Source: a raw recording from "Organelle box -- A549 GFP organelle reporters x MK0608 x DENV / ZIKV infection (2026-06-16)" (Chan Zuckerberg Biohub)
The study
Live human lung adenocarcinoma A549 cells, each well carrying one GFP organelle marker and one mCherry virus reporter, are filmed with dengue virus, Zika virus or no infection, with MK-0608 (an inhibitor of viral genome replication) or its solvent DMSO.

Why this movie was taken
It is one field of 16 for dengue infection with DMSO (well C3); uninfected and MK-0608 wells are the comparisons. It was not chosen for what it shows. Top left: GFP-G3BP1, a stress granule marker (maximum projection, which may not span the whole cell depth). Top right: label-free phase, one plane. Bottom left: mCherry pAL40, a dengue infection sensor; from general knowledge, such sensors are anchored in the endoplasmic reticulum and move into the nucleus once cut by the viral protease. Bottom right: merge, GFP green, mCherry magenta. Spinning-disk confocal, 0.353 µm per pixel. Only four frames, 0, 6, 12 and 18 h after the first; filming began a few hours after virus was added, dose not given. Cells can move, divide or detach unseen between frames. Display gamma is 0.7, bright parts can saturate, and bleaching, drift and focus are uncorrected.

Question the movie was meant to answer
How do the G3BP1 signal, the sensor signal and the cells look over time in a dengue-infected, vehicle-treated well?

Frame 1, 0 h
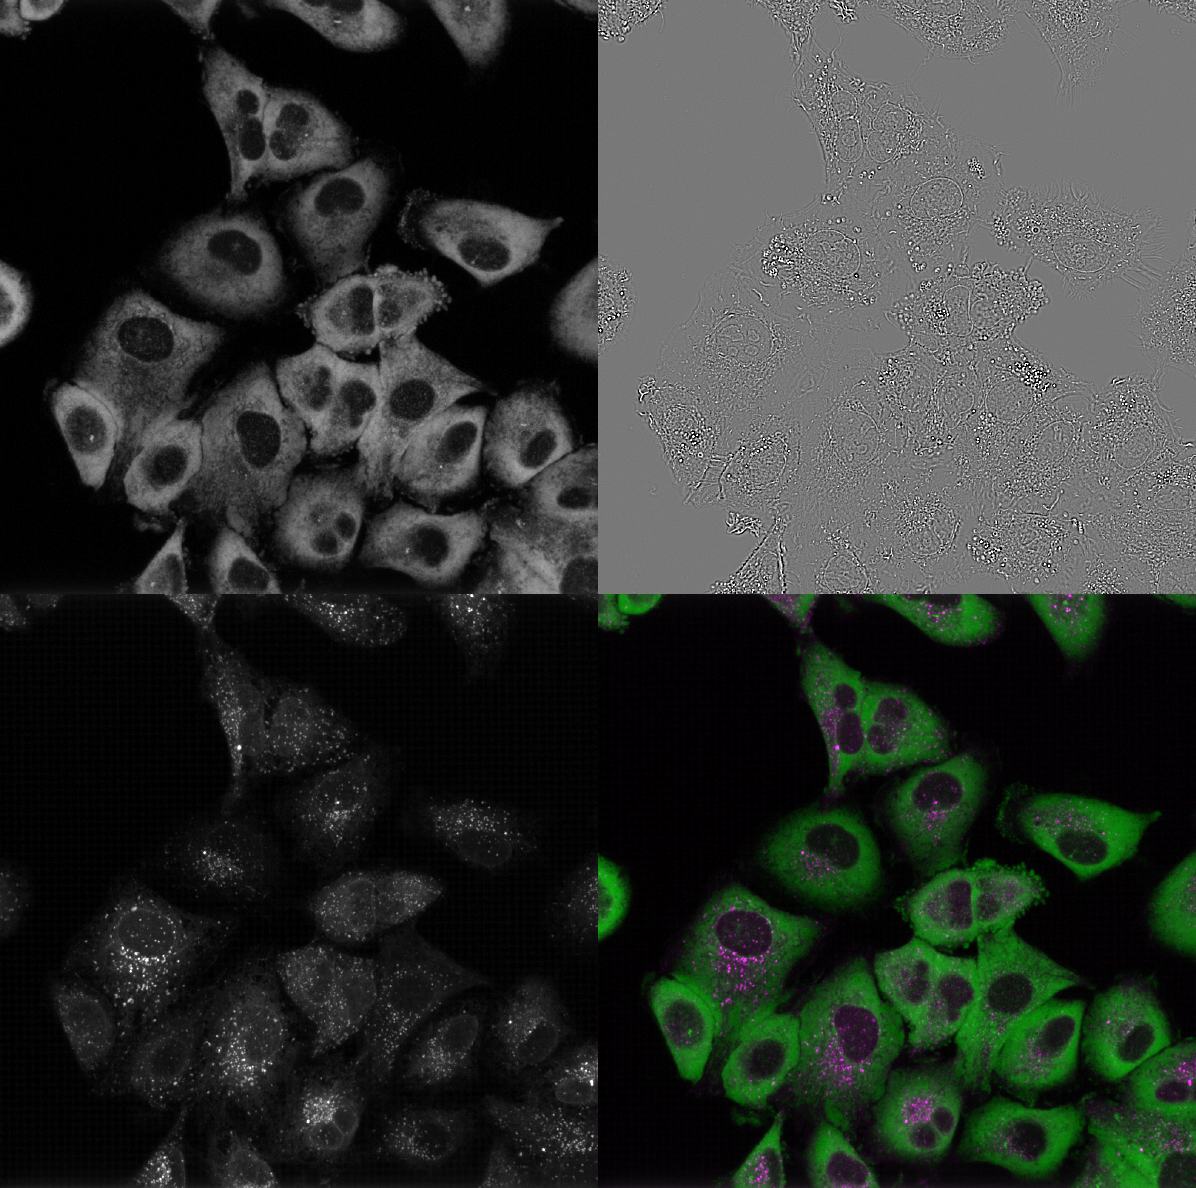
These A549 cells carry two reporters that follow different sides of a dengue infection. G3BP1 is an RNA-binding protein that normally stays dispersed in the cytosol. When stress kinases stall translation, for instance after PKR senses double-stranded RNA, it condenses with untranslated mRNA into stress granules; in other work, flaviviruses often suppress this response. The pAL40 sensor should sit on the ER, where dengue translates its polyprotein and replicates its genome. Cleavage by the viral NS2B-NS3 protease should release mCherry to the nucleus, so nuclear gain would report viral protein activity. Without MK-0608, replication is free to proceed.

A few hours after virus addition, the cells look largely unstressed. G3BP1 fills the cytoplasm evenly and is excluded from nuclei, with only an occasional small punctum in a few cells, too sparse to indicate a granule response. The sensor shows a weak haze, a faint nuclear rim in some cells and many puncta clustered beside the nucleus. These puncta are probably endolysosomes holding acid-resistant mCherry, rather than viral structures. Two large cells have faintly sensor-positive nuclei, but no nucleus stands out strongly; this may be baseline or overlying ER. Most cells are spread and attached, and two close pairs, one with a blebbed margin, may be recent daughters. Infection is not yet evident.

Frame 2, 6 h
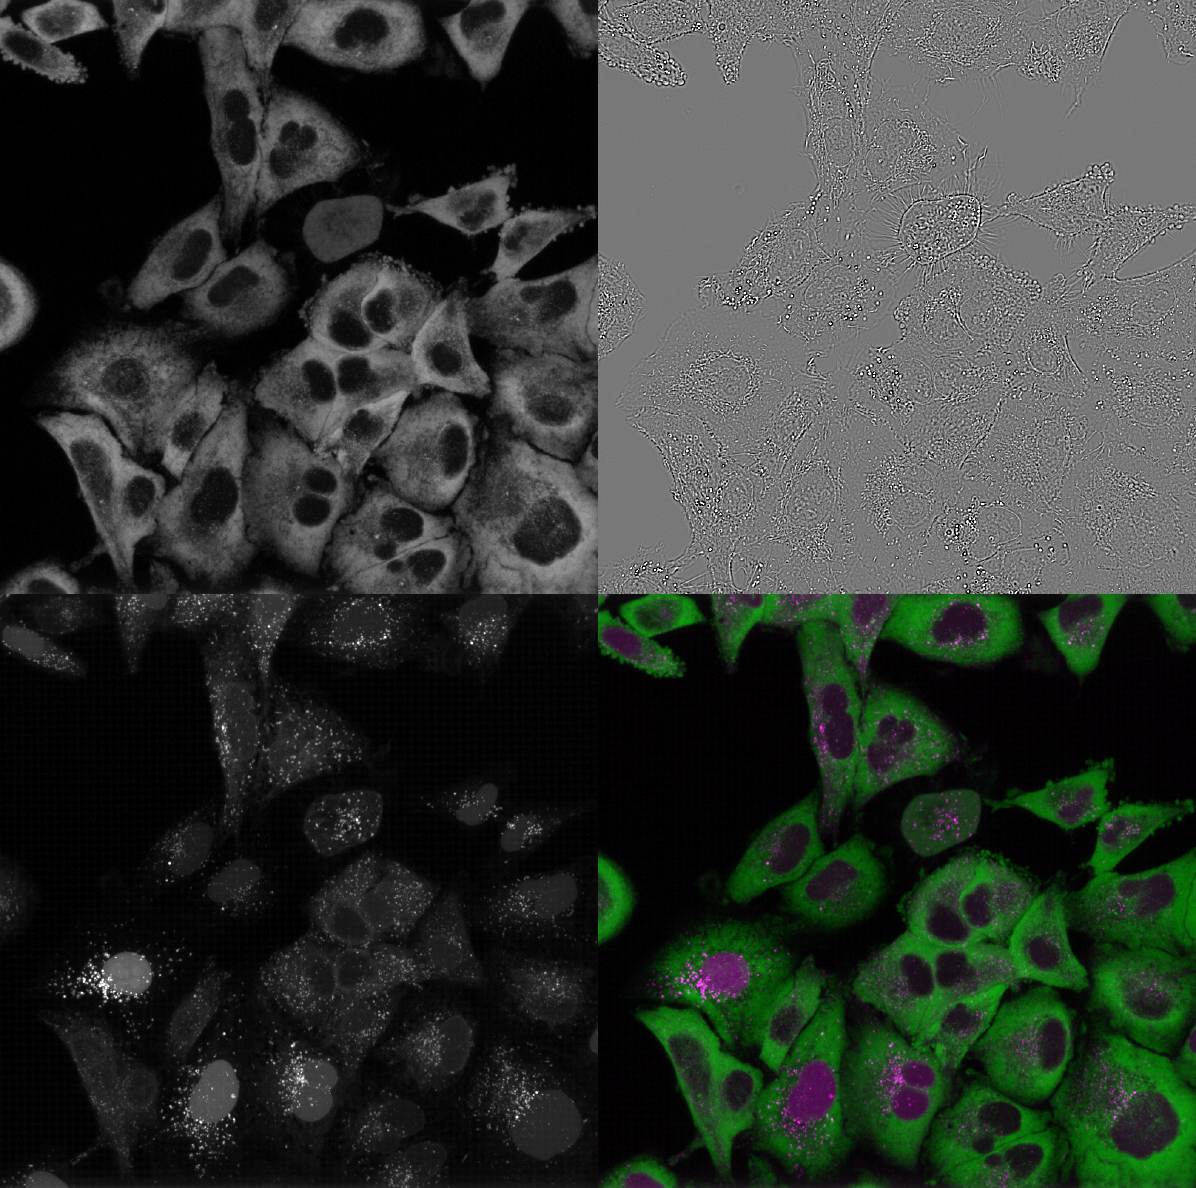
Dengue protease has probably become active in a subset of cells: the pAL40 sensor now fills several nuclei, most strongly in three neighbouring cells in the lower left part of the field, one of them with a bilobed or double nucleus. Two of these showed mainly a perinuclear rim at 0 h and now have filled nuclei, as expected if mCherry is cut from the ER and imported. Roughly four in ten measured nuclei now exceed twice their surrounding cytoplasm, against almost none at 0 h and almost none in two uninfected fields at this time, which makes background cleavage unlikely. Other nuclei gain less and many remain dark, so infection, sensor level or timing probably differs between cells. The strongest responders already carried much sensor, which may exaggerate the contrast.

G3BP1 stays diffuse even in these cells, with no stress granule response. Viral suppression or too little stress could explain this, and six-hour sampling could miss transient granules.

The population is still attached and proliferating. One cell has rounded up on retraction fibres, with G3BP1 throughout and no nuclear void, so it is probably in mitosis. Beside it, two small, similar cells with blebbed margins and moderately sensor-filled nuclei are probably recent daughters.

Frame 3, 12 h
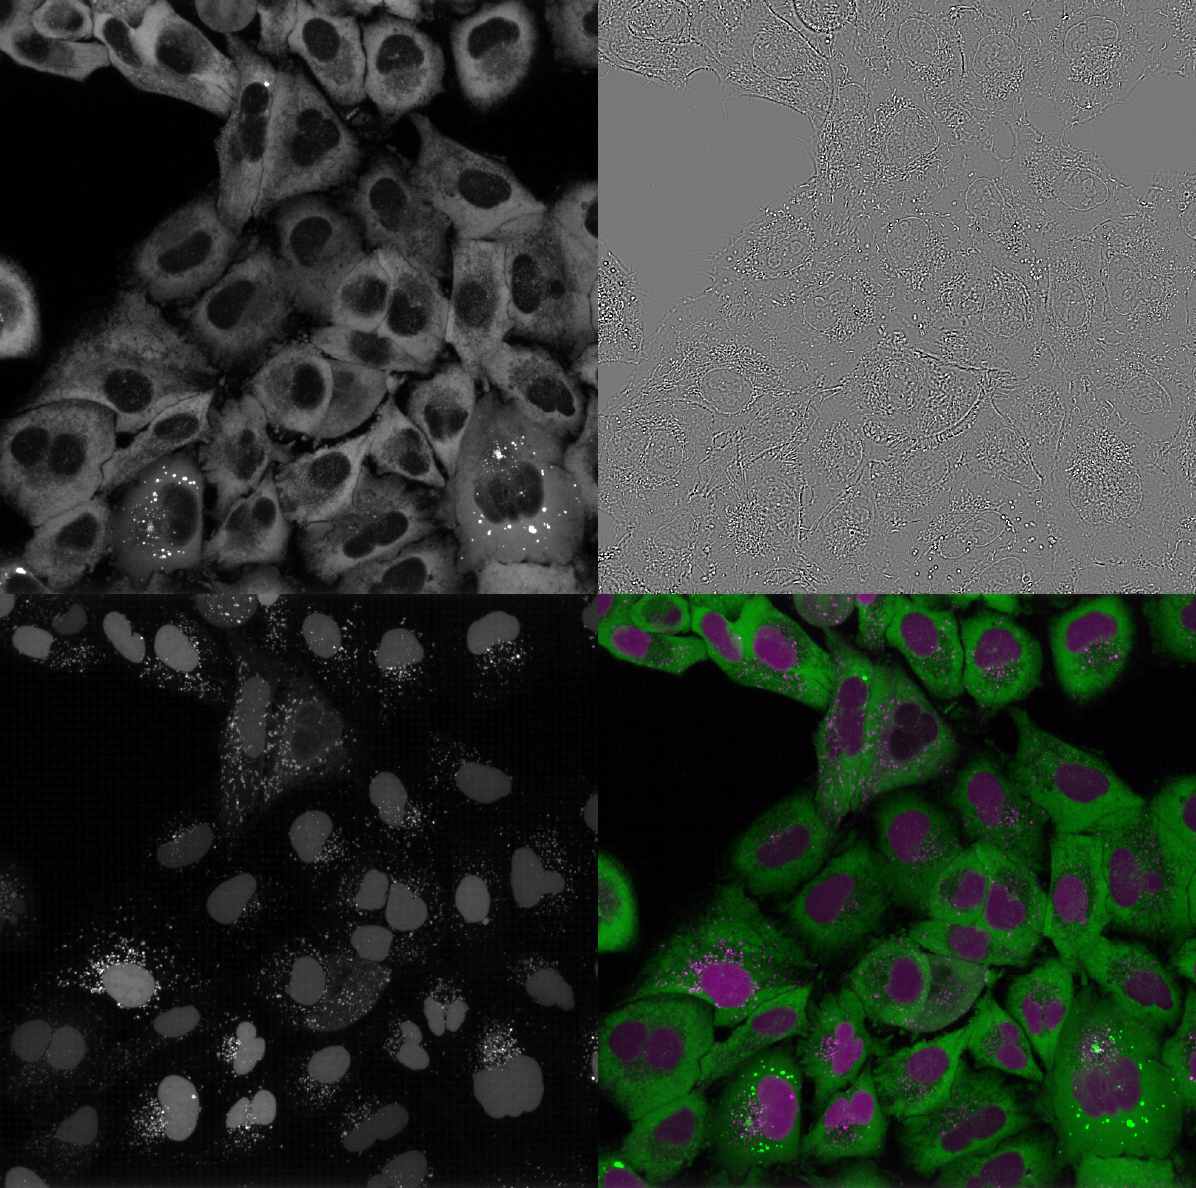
Viral protease activity has probably spread from a few cells to nearly the whole field: about eight in ten measured nuclei now exceed twice their surrounding cytoplasm, including many that were dark at 6 h. The cytoplasmic haze has fallen several-fold as nuclei filled, which fits cleavage and import better than more sensor expression alone. Two uninfected fields show almost no such nuclei, and two infected MK-0608 fields only a fifth to a third, so the conversion depends on infection and is held back by blocking replication. Two adjoining cells at the top lag, one with a still-dark, lobed nucleus, and keep sensor in the cytoplasm, probably on ER.

G3BP1 has now condensed into bright granules in two large cells with sensor-filled nuclei, with bright clumps in a third at the lower left edge. The cytosol of the two large cells is dimmer than at 6 h, as if G3BP1 were drawn from the diffuse pool, and most granules are separate from sensor puncta. These are probably stress granules, perhaps triggered by PKR. Yet the strongest sensor responder has none, so protease activity does not suffice.

The cells remain attached and cover more of the gap, with no obvious death. A rounded cell at the top edge and another in the centre have G3BP1 and sensor throughout and no nuclear void, so they are probably in mitosis rather than slow to convert.

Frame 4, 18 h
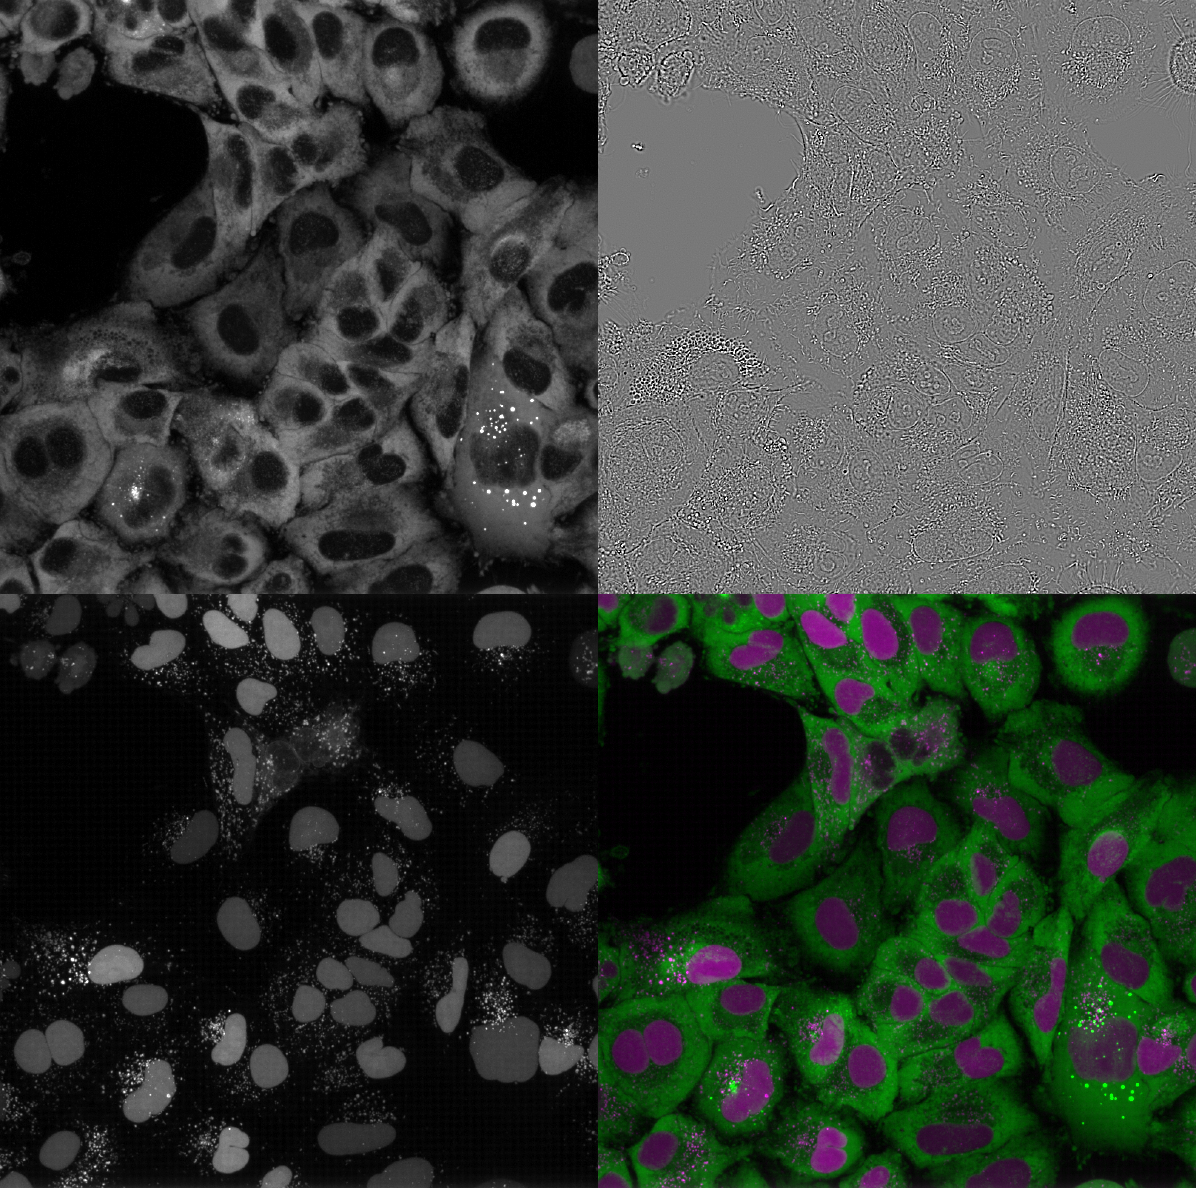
Nearly every cell still holds cleaved-looking pAL40 sensor in its nucleus, and the typical nuclear signal has risen by nearly half since 12 h, so cleavage probably continues; some nuclei, including the largest, have stopped gaining. Infected MK-0608 fields have reached only a little over half of nuclei, so the inhibitor delays conversion without abolishing it. Of the two lagging cells, one now has a brighter nucleus; the other keeps dark nuclei and cytoplasmic sensor, and has retracted.

G3BP1 granules remain confined to few cells. The largest cell keeps about as many as at 12 h. The smaller granule-bearing cell, farther toward the gap, has dropped from about thirty to about nine, with total granule area roughly halved and most of the rest beside the nucleus, suggesting partial disassembly with some fusion. Another sensor-positive cell has fine new puncta, and one at the top edge with a many-lobed nucleus has bright clumps. The lower-left edge cell's clumps are gone, or the cell moved out.

The strongest sensor responder still lacks discrete granules. G3BP1 is concentrated in a broad patch beside its nucleus, and its cytoplasm is full of vacuole-like bodies that exclude G3BP1, plausibly swollen ER, endolysosomes or lipid droplets.

Proliferation probably continues. Two small, lobed cells side by side at the gap, each with G3BP1 and sensor throughout and no nuclear void, look more like a pair finishing division than dying cells, though death is not excluded. A round cell on retraction fibres is probably in mitosis, and the likely mitotic cell in the centre at 12 h is replaced by clustered small nuclei.

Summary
These A549 cells report two sides of a dengue infection: viral protease activity, through an ER-anchored sensor that should release mCherry to the nucleus when cut, and stress granule assembly, through G3BP1. At 0 h G3BP1 was diffuse in the cytoplasm, while the sensor was mostly haze, faint nuclear rims and perinuclear puncta, with no strongly filled nucleus. By 6 h the sensor filled several nuclei, strongest in three neighbours, without granules. By 12 h most nuclei held it and cytoplasmic haze had faded, as expected if replication supplied protease in most cells. G3BP1 then condensed in two cells with sensor-filled nuclei, with clumps in a third at the edge. By 18 h nuclear sensor was nearly universal and brighter. The largest cell kept its granules, a smaller cell lost most of its own, another had fine puncta and one at the top edge had clumps. One early responder filled with vacuole-like bodies. Most cells stayed attached, and probable mitoses or recent daughters appeared through 18 h, so early infection did not stop division; no death was clear.

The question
The movie answers this well for the sensor. Nuclei exceeding twice their surrounding cytoplasm rose from about 5% of those measured at 0 h to 38%, 82% and 90% at 6, 12 and 18 h. Two uninfected fields stayed at or below 4%, and two infected MK-0608 fields reached only 20 to 32% at 12 h and 54 to 57% at 18 h. Conversion therefore depends on infection and is delayed, not abolished, by the inhibitor in those fields. In other work with a similar sensor, nuclear signal began about 8 h after dengue infection (PMC9640912). G3BP1 stays diffuse in most cells, and prominent granules appear in only a few at 12 and 18 h. The population remains largely attached and becomes denser. Few fields from single wells limit these comparisons, six-hour gaps could miss transient granules, and cell identities are uncertain where cells moved or divided.

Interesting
First, granules do not follow the sensor closely. Of the two clearest granule-forming cells, one was a strong responder at 6 h and the other, the largest, only a weak one, while the strongest responder formed none. In infected MK-0608 wells a few cells carried similar granules without a filled nucleus; the two uninfected fields showed no comparable cell. Granules may mark another step of infection, or unrelated stress. In other work dengue promoted granules only when the host ATPase VCP was inhibited (PMC8857493), so their rarity fits viral suppression. Confidence is low with so few cells. Frequent imaging, double-stranded RNA staining and PKR knockout would test this.

Second, one cell near the gap, with lobed or multiple nuclei, kept its nuclei dark through 18 h beside a neighbour that converted. It may have escaped infection, restricted replication or failed to import the fragment. The observation is fairly secure; the cause is unknown. Staining for NS3 and viral RNA would separate these.

Third, the strongest early responder acquired abundant vacuole-like bodies by 18 h, with G3BP1 gathered near its nucleus. Swollen ER, endolysosomes or lipid droplets are possible, and high sensor expression could contribute. The bodies are clear; a viral cause is a guess. ER, LAMP1 and lipid markers in infected, MK-0608 and uninfected wells would help.

